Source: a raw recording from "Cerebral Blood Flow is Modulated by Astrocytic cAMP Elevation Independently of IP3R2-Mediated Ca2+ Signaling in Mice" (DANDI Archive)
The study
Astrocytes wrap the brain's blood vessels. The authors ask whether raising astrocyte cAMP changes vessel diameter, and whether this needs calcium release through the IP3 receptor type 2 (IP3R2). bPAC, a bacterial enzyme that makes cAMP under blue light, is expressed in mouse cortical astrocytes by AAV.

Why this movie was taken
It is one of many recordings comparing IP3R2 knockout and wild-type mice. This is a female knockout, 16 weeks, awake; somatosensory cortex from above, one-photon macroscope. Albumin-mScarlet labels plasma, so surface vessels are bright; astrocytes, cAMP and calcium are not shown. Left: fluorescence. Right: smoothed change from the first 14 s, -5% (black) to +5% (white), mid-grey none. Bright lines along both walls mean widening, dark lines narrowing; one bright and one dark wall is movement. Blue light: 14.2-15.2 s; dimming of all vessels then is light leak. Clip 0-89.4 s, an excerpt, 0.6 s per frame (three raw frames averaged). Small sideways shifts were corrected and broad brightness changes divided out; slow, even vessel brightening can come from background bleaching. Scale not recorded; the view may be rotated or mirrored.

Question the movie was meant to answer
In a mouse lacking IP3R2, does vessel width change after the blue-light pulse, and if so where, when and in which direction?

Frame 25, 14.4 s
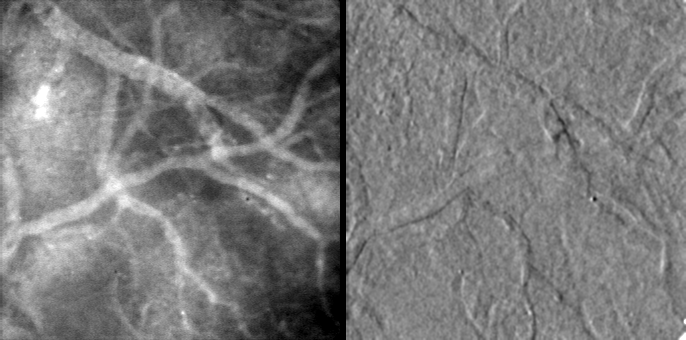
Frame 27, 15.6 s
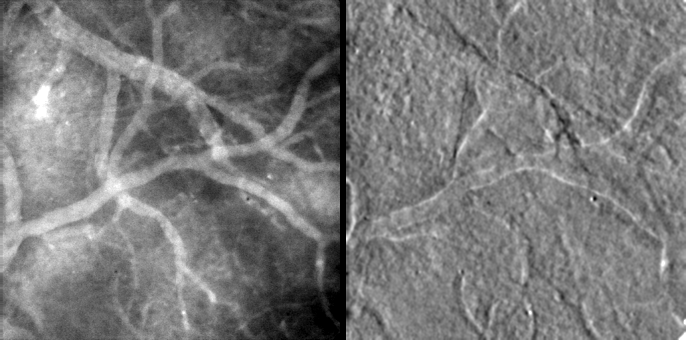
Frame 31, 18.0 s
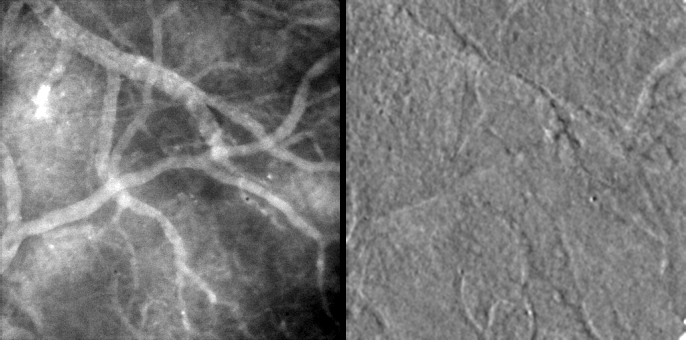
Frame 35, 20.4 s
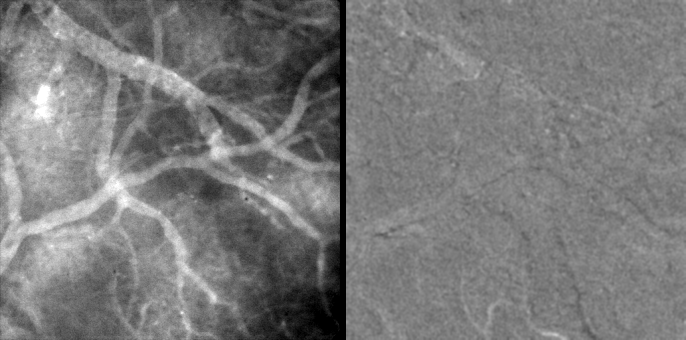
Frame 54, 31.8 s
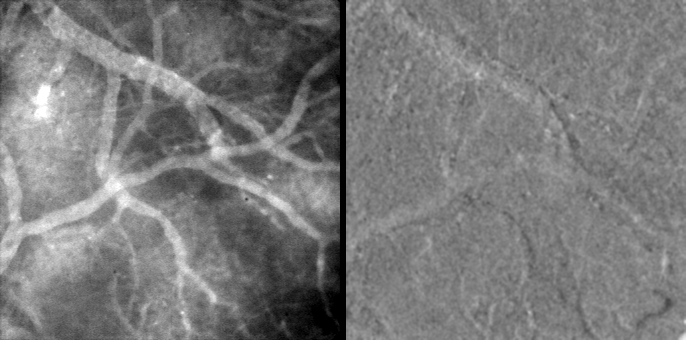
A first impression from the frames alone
One vessel tree repeatedly widens and recovers within about 1-3 s at cortical shifts, with or without light, in an IP3R2 knockout. Frames and notes: paired or opposite wall lines appear at 15.0-17.4, 33.0-34.2, 46.8-47.4, 61.8-63.6, 72.0 and 75.6 s (about 4-8%). The upper trunk does not widen, and the widening often ends while tissue is still displaced. Falling from about 7-8% to 1-3% in about a second is fast for a return of smooth-muscle tone. Inference: besides arousal-driven relaxation, a brief rise in arterial transmural pressure during bracing, with the brain shifting in the skull, could stretch the arteries and explain both speed and tree selectivity. The light-locked event looks like the later ones, so it cannot be assigned to cAMP from this movie.

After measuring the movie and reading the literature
Brief artery widening at most brain shifts
In awake mice, brain-surface arteries widened by about a tenth for two to three seconds at 13 of 15 measured shifts of the brain, 8 of 10 of them away from the light pulse, while presumed veins did not; the cause is untested here but fits the known artery response to fidgets and startle.

No behaviour, pressure, raw-rate or light-only data are available, so the cause is not tested here.

What is seen is firm. The lower trunk and its arch, 11-15 px wide, widen by 10-13% at about 16, 33.6 and 63 s and less at three later shifts, against noise of 1.3-1.7%. The large events last 1.9-2.6 s at half height. The upper trunk, presumed a vein, rises at most 1.3% at the six shifts, although the same fit reports an artificial 10% enlargement of it.

When shifts are picked from tissue displacement alone, an artery widening follows 13 of 15: 5 of 6 in this movie, 11 of 12 over four knockout recordings, 2 of 3 in two wild types. Away from the light the count is 8 of 10. So the claim is "most shifts in knockouts". In wild types, widening above 6% is also common in quiet windows (29 of 117 and 35 of 126), so the tie to shifts is not firm there, and the knockouts cannot be called different. The light-pulse widening exceeds quiet variation in all four knockout recordings, is borderline in one wild type and absent in the other.

The excerpt averages three raw frames and corrects sideways shifts. Simulated smear of three averaged frames up to 3 px, defocus and contrast changes give -8.3 to +0.9%, mostly narrowing, so averaging does not make this widening. Averaging does hide the true rise time. Displacement explains 16% of width variance, and arteries return to rest while tissue stays shifted. Still, no large widening occurs without displacement in this movie.

The reader was right that the light-locked event cannot be assigned to cAMP here. The claim that the speed is unusual is not supported for the rise: awake pial arteries dilate 7.5% with a peak 1.3-2 s after a 0.3 s stimulus. The fall, 10% in 1.2 s, remains uncompared. Published movement-evoked dilation is blocked by local neural silencing and unaffected by drugs that alter heart rate and pressure. I infer ordinary fidget or startle dilation, about 80%. Timing does not settle the pressure idea: the one-frame lag appears in two of five movies, none in three.

The nearest paper, from the same laboratory, reports artery dilation to a blue LED in opsin-free awake mice and suggests startle. Functional hyperaemia is already known to be intact without IP3R2. What is left is a caution for reading the first seconds after light in awake mice. The source paper itself could not be read; its record lists startle as a comparison.

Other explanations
1. Passive stretch by a brief transmural pressure rise (the reader's idea): about 10%. For: speed, selectivity, and lag of width behind displacement of zero in three of five movies. Against: published muscimol block and drug results, and width recovers while tissue is still displaced. The one-frame lag (0.6 s) was found in only two of five movies, so timing does not decide. Presumed veins not changing is not decisive either, as their pressure is unknown. Needed: pressure recording or raw-rate data; cannot be run here.
2. Imaging, averaging or registration artefact: about 2%. Against: simulations, positive control and stable upper trunk. Tilt, artery-only refraction and the original registration step were not simulated.
3. Astrocyte bPAC/cAMP as main cause of the light-locked event: under 10%. For: above quiet variation in 4 of 4 knockout recordings. Against: matching no-light events (8 of 10 shifts). Needed: light-only controls, not available. A small or slow cAMP effect is not excluded.
4. Direct photodilation in naive mice (PMC5290324, abstract only): could add to the light event, cannot explain the others.
5. Vasomotion independent of movement: weak in knockouts; more open in the wild types, given their frequent quiet-window widening.

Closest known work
Nearest: PMC10487464 (opened, passages): same lab, albumin-mScarlet, thinned skull, awake, blue LED; controls dilate 17.9%, opsin mice 14.5%, ascribed to seeing the light and startle; spontaneous diameter changes recorded. Differs: Opto-alpha1AR, 3 s light, no event-by-event match to tissue shift in the passages read, no IP3R2 knockout.
PMC8802326 (opened, passages): review; twitches and fidgets drive arterial dilation, neural rather than pressure driven. Differs: no bPAC or knockout.
PMC7556878 (opened, passages): locomotion dilates pial arterioles rapidly, blocked by muscimol. Differs: locomotion bouts.
PMC7481125 (opened, passages and results): awake pial arteries, +7.5%, peak 1.3-2 s. Differs: whisker stimulus.
PMC9780254 (opened, passages): states functional hyperaemia is intact without IP3R2, awake included. Differs: CalEx, whisker stimulation.
Abstracts only, not opened: PMC4181491 (dural vessels constrict on locomotion), PMC5290324, PMC3681769.
Left as new: only the event count matching artery width to tissue shift in IP3R2 knockouts, an expected case of a known effect.

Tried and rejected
Fits that railed or returned zero for several segments of other movies were replaced by a centred half-maximum method; unreliable segments were dropped (e.g. rec_16130423 A4, rec_16130414 C1-C2). The first rec_16130414 artery fit was unusable and redone. A first positive control enlarged the image about distant points and was invalid for the upper trunk; redone about each vessel. A check stopped on a formatting error and a check on a library argument; both were rerun. Dimming of straight, probably dural, vessels in rec_16130428 was too noisy to claim. A coincidence near 32-33 s in three movies (rec_16130427, 16130428, 16130423) is unexplained; no second stimulus is recorded. Narrowing at frame 25 was not interpreted (smear plus light leak). My earlier wording, that widening comes at each shift and follows the light in five of six movies, was too wide and is withdrawn.

